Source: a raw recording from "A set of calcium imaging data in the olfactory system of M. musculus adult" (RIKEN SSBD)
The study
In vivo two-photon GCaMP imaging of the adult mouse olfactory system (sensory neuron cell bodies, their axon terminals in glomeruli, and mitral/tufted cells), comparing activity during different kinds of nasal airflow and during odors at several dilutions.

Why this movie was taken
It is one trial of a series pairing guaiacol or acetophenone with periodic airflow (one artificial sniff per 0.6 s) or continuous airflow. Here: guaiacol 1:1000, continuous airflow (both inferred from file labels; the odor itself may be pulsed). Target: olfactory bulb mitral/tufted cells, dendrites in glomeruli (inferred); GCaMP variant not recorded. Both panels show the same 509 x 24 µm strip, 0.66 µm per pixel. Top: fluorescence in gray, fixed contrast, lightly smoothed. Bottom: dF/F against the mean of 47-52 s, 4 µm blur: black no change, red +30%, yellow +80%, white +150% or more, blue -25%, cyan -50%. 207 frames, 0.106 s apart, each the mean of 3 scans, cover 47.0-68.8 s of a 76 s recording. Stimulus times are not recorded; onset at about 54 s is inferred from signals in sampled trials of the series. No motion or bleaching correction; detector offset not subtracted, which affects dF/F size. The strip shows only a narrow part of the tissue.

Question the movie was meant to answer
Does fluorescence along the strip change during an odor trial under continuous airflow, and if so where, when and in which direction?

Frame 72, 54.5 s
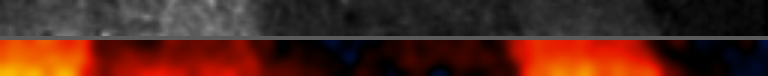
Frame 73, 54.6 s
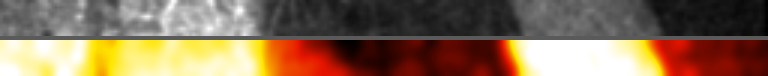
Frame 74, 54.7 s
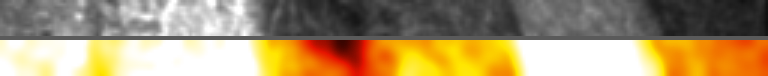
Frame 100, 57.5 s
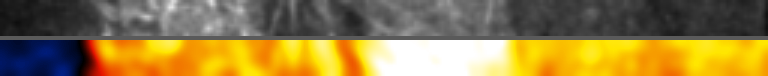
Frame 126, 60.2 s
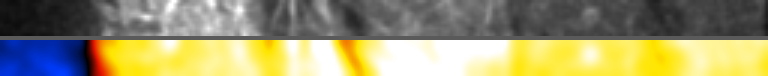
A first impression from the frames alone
One of the fastest, strongest responders hardly follows the pulses and is silenced while the odor rhythm continues. Seen: the end stretch jumps to about 140% with the first wave, decays with only faint shoulders, crosses baseline near 56.8 s and reaches about -20% by 60.2 s. The adjoining tuft, across a border of roughly 10-15 µm, still beats at about 100%. Scattered light from that tuft would mask suppression, so the real loss may be deeper. Inference: a very sensitive receptor could saturate, so its axons stop following pulses, then adapt or enter depolarization block; late GABA-mediated inhibition is the main alternative. The notes report that acetophenone drives this stretch throughout, so the dropout depends on the odor and is not a fixed property of the tissue.

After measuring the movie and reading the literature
Odor switches one smell channel on, then off
In one strip of a mouse's smell-processing centre, in 3 of 3 guaiacol movies, the stretch at the left end fires briefly when the odor arrives and then stops following the odor pulses within about three seconds while its neighbours keep following them; the cause is not known.

The tests that would settle the cause (dose series, sensory-terminal imaging, GABA blockers, measured odor delivery) do not exist among these movies and could not be run. What follows separates what is seen from what is guessed.

Seen: each glomerulus of the olfactory bulb collects one receptor type's axons. In this strip several sharply bordered stretches, probably separate glomeruli, brighten with guaiacol and mostly beat every 0.6 s. The stretch at the left end rises among the first (54.5 s), shows two or three weak shoulders, crosses baseline near 56.8 s and settles about 20% below it, while the tuft beside it keeps beating. Its late rhythm is about 1% of the tuft's, at or barely above noise, uniformly across the stretch. This holds in 3 of 3 guaiacol movies. In 2 of 2 acetophenone movies the same pixels follow every pulse, at higher brightness. All are from one field, and the odors had different dilutions, so odor and dose cannot be separated. Two details of the first report fail: it is not the strongest responder, and scattered tuft light is negligible more than about 20 um from the border.

One periodic guaiacol trial adds more. Before odor this stretch beats to airflow alone. That beat is lost as well, stays lost for nearly four seconds after the odor rhythm ends, and returns at twice its size. A second stretch (190-228 um) behaves similarly in the periodic acetophenone trial, but not with continuous airflow.

The favoured reading is that a channel driven too hard desensitizes or blocks, about 50%. Several measurements go against it. After guaiacol the tuft and the 450-500 um stretch also lose airflow beats, so the lasting loss is not special to this channel. In both continuous-airflow guaiacol trials, another stretch is back below baseline by 66.8 s, yet the end stretch remains near half its baseline to 68.8 s, so recovery on washout is unconfirmed. The 250-330 um stretch stays strongly bright without falling silent. Bulb inhibition, about 38%, remains a serious rival: the one inhibition-like effect seen here, acetophenone on the tuft, is partial and ends with the odor, but strong inhibition within the glomerulus is not excluded.

The likely source paper, Iwata et al. 2017, could not be opened, so whether it plots this is untested. The nearest paper opened, PMC8059884, already shows strongly adapting and excited-then-suppressed glutamate input to mitral/tufted cells, varying with odor and dose. What is left as new is this repeatable example, plus an airflow-response loss with enlarged return seen in one guaiacol trial. It is a well-measured new case of a known kind, not evidence for a new mechanism.

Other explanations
1. Bulb inhibition (GABA, within or between glomeruli), about 38%. For: delayed silence, sub-baseline signal, and the tuft and 450-500 um stretch losing clean-air beats after guaiacol in 144; nonmonotonic mitral/tufted glomeruli are attributed to inhibition (PMC11908152). Against: acetophenone's suppression of the tuft in 139 cuts beats only from 201-204 to 105-131 and ends with the odor (212 at 61-62.5 s). The 250-330 and 350-425 um stretches are at least as active under acetophenone while the end beats fully, so neither suffices alone. Strong intraglomerular inhibition is not excluded.
2. Inverse agonism or antagonism at the receptor, about 5%. Against: strong excitation comes first.
3. Failure downstream of sensory somata (presynaptic GABA-B, transmitter depletion), about 6%. Not separable here.
4. Optical artefact, about 1%. Against: sharp border, stable registration, uniform loss, odor-dependence, recovery in 144.

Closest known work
Nearest opened: PMC8059884, eNeuro 2021, glutamate imaging on mitral/tufted dendrites. Same: inhalation-locked signals become highly adapting at higher concentration; biphasic excited-then-suppressed responses in 3.5% of pairs (26/748); patterns depend on glomerulus and odor; suppression usually accompanied by reduced glutamate, which the authors say could reflect sensory adaptation, receptor inhibition or reduced external-tufted drive. Left as new: this glomerulus-odor case, and in one trial loss of clean-air beating with enlarged return; not seen in the passages read.
PMC11908152 (opened), 2025 preprint: nonmonotonic mitral/tufted glomeruli, attributed to bulb inhibition; the authors say it is not rapid adaptation. Here the fall is within a trial.
PMC6666444, Lecoq et al. 2009, 'Peripheral adaptation codes for high odor concentration in glomeruli' (tried, not available; known through citations): probably the closest mechanism.
PMC4672005 (opened): concentration and adaptation dependence of mitral/tufted firing over sniffs.
PMC5890244 (opened): strongest M72 ligand gives stereotyped early excitation; no such dropout in passages read.
PMC7335155 (opened): antagonism in sensory neurons; different design.

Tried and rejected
Scattered tuft light masking suppression: rejected beyond about 20 um from the border. Motion or focus: shifts at or below 0.4 display px. Black-level clipping and duplicate frames: rejected. Indicator ceiling: same pixels go about 1.8 times higher with acetophenone. Slow indicator decay alone: 0.82-0.89 s against 0.25 s. One patch driving the average: rejected, uniform in 6 sub-areas. Lateral inhibition from 250-330 or 350-425 um as sufficient cause: not supported. 'Strongest responder': not supported. My own earlier claim that the outlasting loss is peculiar to the end stretch: withdrawn, because the tuft and 450-500 um also lose clean-air beats after guaiacol. Washout as general account: weakened by 142 and 141. Ten searches by title and abstract found no report of airflow-response loss with enlarged recovery.

